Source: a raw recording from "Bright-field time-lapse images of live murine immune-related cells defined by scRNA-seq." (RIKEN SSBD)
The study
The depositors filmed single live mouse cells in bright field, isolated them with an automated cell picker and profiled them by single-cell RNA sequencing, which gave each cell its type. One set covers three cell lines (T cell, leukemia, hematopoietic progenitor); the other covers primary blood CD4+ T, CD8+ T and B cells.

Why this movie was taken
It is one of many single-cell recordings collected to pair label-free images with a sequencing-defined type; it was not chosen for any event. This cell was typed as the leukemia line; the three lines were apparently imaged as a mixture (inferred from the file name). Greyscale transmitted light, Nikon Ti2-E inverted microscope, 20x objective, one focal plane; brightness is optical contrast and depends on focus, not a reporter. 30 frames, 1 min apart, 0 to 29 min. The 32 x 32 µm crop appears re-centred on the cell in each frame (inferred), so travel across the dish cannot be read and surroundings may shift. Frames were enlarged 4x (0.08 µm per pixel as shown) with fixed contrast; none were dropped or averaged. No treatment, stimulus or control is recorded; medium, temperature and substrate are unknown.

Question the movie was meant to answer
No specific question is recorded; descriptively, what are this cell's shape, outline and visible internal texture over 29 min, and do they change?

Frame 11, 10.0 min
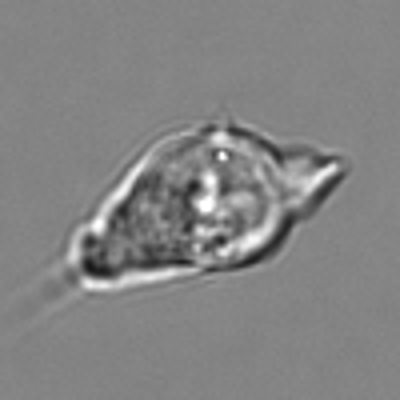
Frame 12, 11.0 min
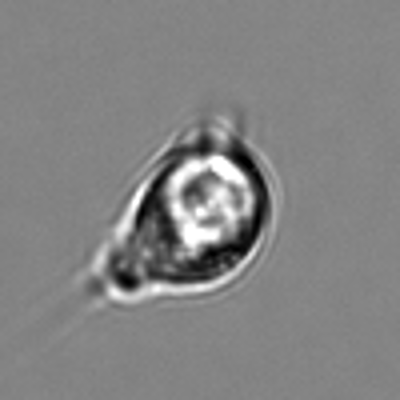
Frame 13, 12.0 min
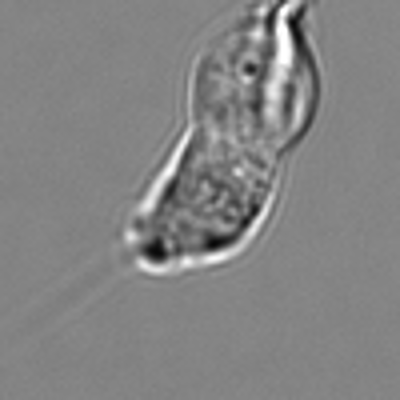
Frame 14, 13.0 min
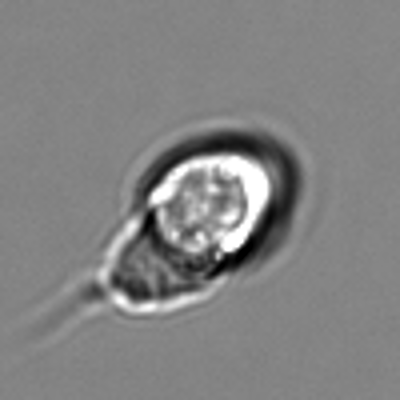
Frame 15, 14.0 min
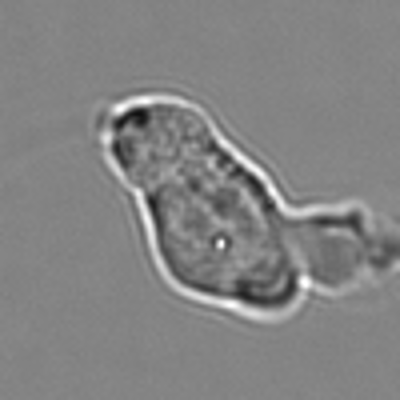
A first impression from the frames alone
The front lifts and rounds just before each large turn, as if the cell lets go, pivots on its tether and replants. Seen: at 10 min edge contrast reverses around the front half only. At 11 and 13 min the front is a strongly refractile dome while the rear keeps its ordinary outline. Each dome is followed one minute later by an extension in a new direction: up one flank at 12 min, then on a very different axis at 14 min. The tail swings by about 50° only after the second dome (13 to 15 min). Inference: losing front adhesion may free the body to swing about the rear anchor, so steering would occur by detach, pivot and re-attach rather than by gradual bending. The background does not predict this coupling. Only two dome-then-turn cases exist, and direction also changes without a dome (16 min), so the order may be chance.

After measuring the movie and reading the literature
A tail-held cell's front rises, then swings once
In one of three tail-bearing mouse leukemia cells, the front half seemed to leave the focal level for about six minutes and the body then swung about 56 degrees within a minute; this happened once, so it does not show that cells steer by letting go.

What would settle this, contact imaging and whole-field position, does not exist for this movie, and the tests that could be run mostly count against steering. What remains is one event in one cell.

The cell is a leukemia cell with a thin tail. The first reader saw bright front domes at 11 and 13 min, each before a turn, and proposed detach, pivot and replant.

The domes are real: strongly dark area is 36 and 45 um2 against at most 20 in the other 28 frames, and the body outline is smaller. The rear edge and background stay ordinary, so focus drift alone does not explain them. Enlargement, fixed contrast and re-centring should not reverse half an outline, though re-centring hides whether the rear slid.

The two cycles are not there. Front contrast is reversed at 8, 10, 12 and 13 min under all 54 analysis settings, less securely at 9 and 11, and ordinary at 14. The supposed replanted extension at 12 min is itself reversed. The simpler reading is one raised spell with two roundings.

Only one of the two domes precedes a large turn. After the first the axis moves 12 degrees, eighth of 28 other steps; after the second, 56 degrees, the largest of 29. Testing both together gives p = 0.02 for the axis, but 0.089 for the front tip over all steps. Until its last minute the raised spell turns no more than usual, and 5 of 15 six-step windows turn as much. Later tip changes of 40-52 degrees come without domes, two of them without any front reversal. The tail changes direction as well, from 214 degrees at 13 min to 154-170 by 15-17 min, so the visible rear is not a fixed hinge.

Two other tail-bearing leukemia cells show no sustained reversal, and the only bright crescent is followed by 7 degrees. A fourth leukemia cell has reversed rims often, with no extra redirection after its dark frames. The round T and progenitor cells cannot test it.

My account is a loosely attached, tail-held cell whose front was probably raised and which swung once, actively or passively. Raised is inferred from contrast; adhesion, replanting and cause are untested. Rounding in contact remains a serious rival.

No source paper was found. The nearest work opened is PMC3212573: Dictyostelium held only by the tail, with bodies free to wave right and left. What is left as new is a similar state in one mouse leukemia cell and one unreplicated order of lift and swing. Fast contact imaging of many tailed cells would decide it.

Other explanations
1. Front rounds and thickens but stays in contact, then a new pseudopod forms: about 25%. For: outline shrinks at the domes. Against: the front is reversed at 10 and 12 min while extended. Not decidable without contact imaging.
2. Chance order of dome and turn: a rival to the coupling only, and not excluded (one turn; tip p 0.089 over all steps).
3. Passive swing by flow, convection or plate movement: compatible with a raised front, about 25%. For: body and tail swing together. Against: tail direction goes on changing after 14 min. No flow marker to test.
4. Whole-field focus drift: rejected as sole cause (rear edge and background steady).
5. Processing: enlargement and contrast scaling are uniform, and re-centring is a shift, so none should reverse one half of the outline (inference). Re-centring does hide whether the rear slid or pivoted. No frames are averaged. A single plane cannot separate height from optical thickness.

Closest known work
Nearest: PMC3212573 (opened). Dictyostelium attached only by the tail (5-10% of wild type, 83% of talinB-null), body free in suspension, sometimes actively moving right and left ('waving'), still extending pseudopods. Same: tail-held cell with free body that changes direction. Differs: amoeba; tail stays in place; the passages read give no dome or lift timing relative to turns. Left as new: one mouse leukemia cell showing a similar state, and one lift-then-swing order.
PMC5614560 (passages read): HL-60 cells in collagen turn with more pseudopod activity; no front detachment in the passages read.
PMC8058417 (abstract only): local adhesiveness of motile immune cells; not a test of this.
PMC2668753 (abstract only): pseudopods in ordered and new directions; no lifting.
PMC5974884 (opened): short text only, no match.

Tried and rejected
Needed and not possible: contact imaging (height, adhesion), whole-field position (pivot or slide), finer time steps, many lift events. Run and against: all-step pair test for tip, lifted-spell window test, first-dome rank; other3 tip test.
Mixed: dark area against next axis step, rho 0.48 (p 0.03, main, 0-19 min), but 0.09 for tip, -0.20 in other2 and -0.16 in other4; other4 tip 0.46 (p 0.08), other2 tip -0.32 (p 0.10).
Rejected methods: ellipse orientation (ambiguous when round); rim score of a check (64% dark at 13 min but 14% at 11); tail directions at 8-10 min (residuals 18-22 px). A check crashed and was rerun as 30; a check returned nothing and was rerun as 40. The first version left out late frames because the rounded cell has a poor axis; they are now reported. Band also <=0 at 26 min (96% of settings) and 28 min (67%), followed by axis steps of 7 and 13 deg and tip steps of 30 and 52 deg, so it is mixed evidence.

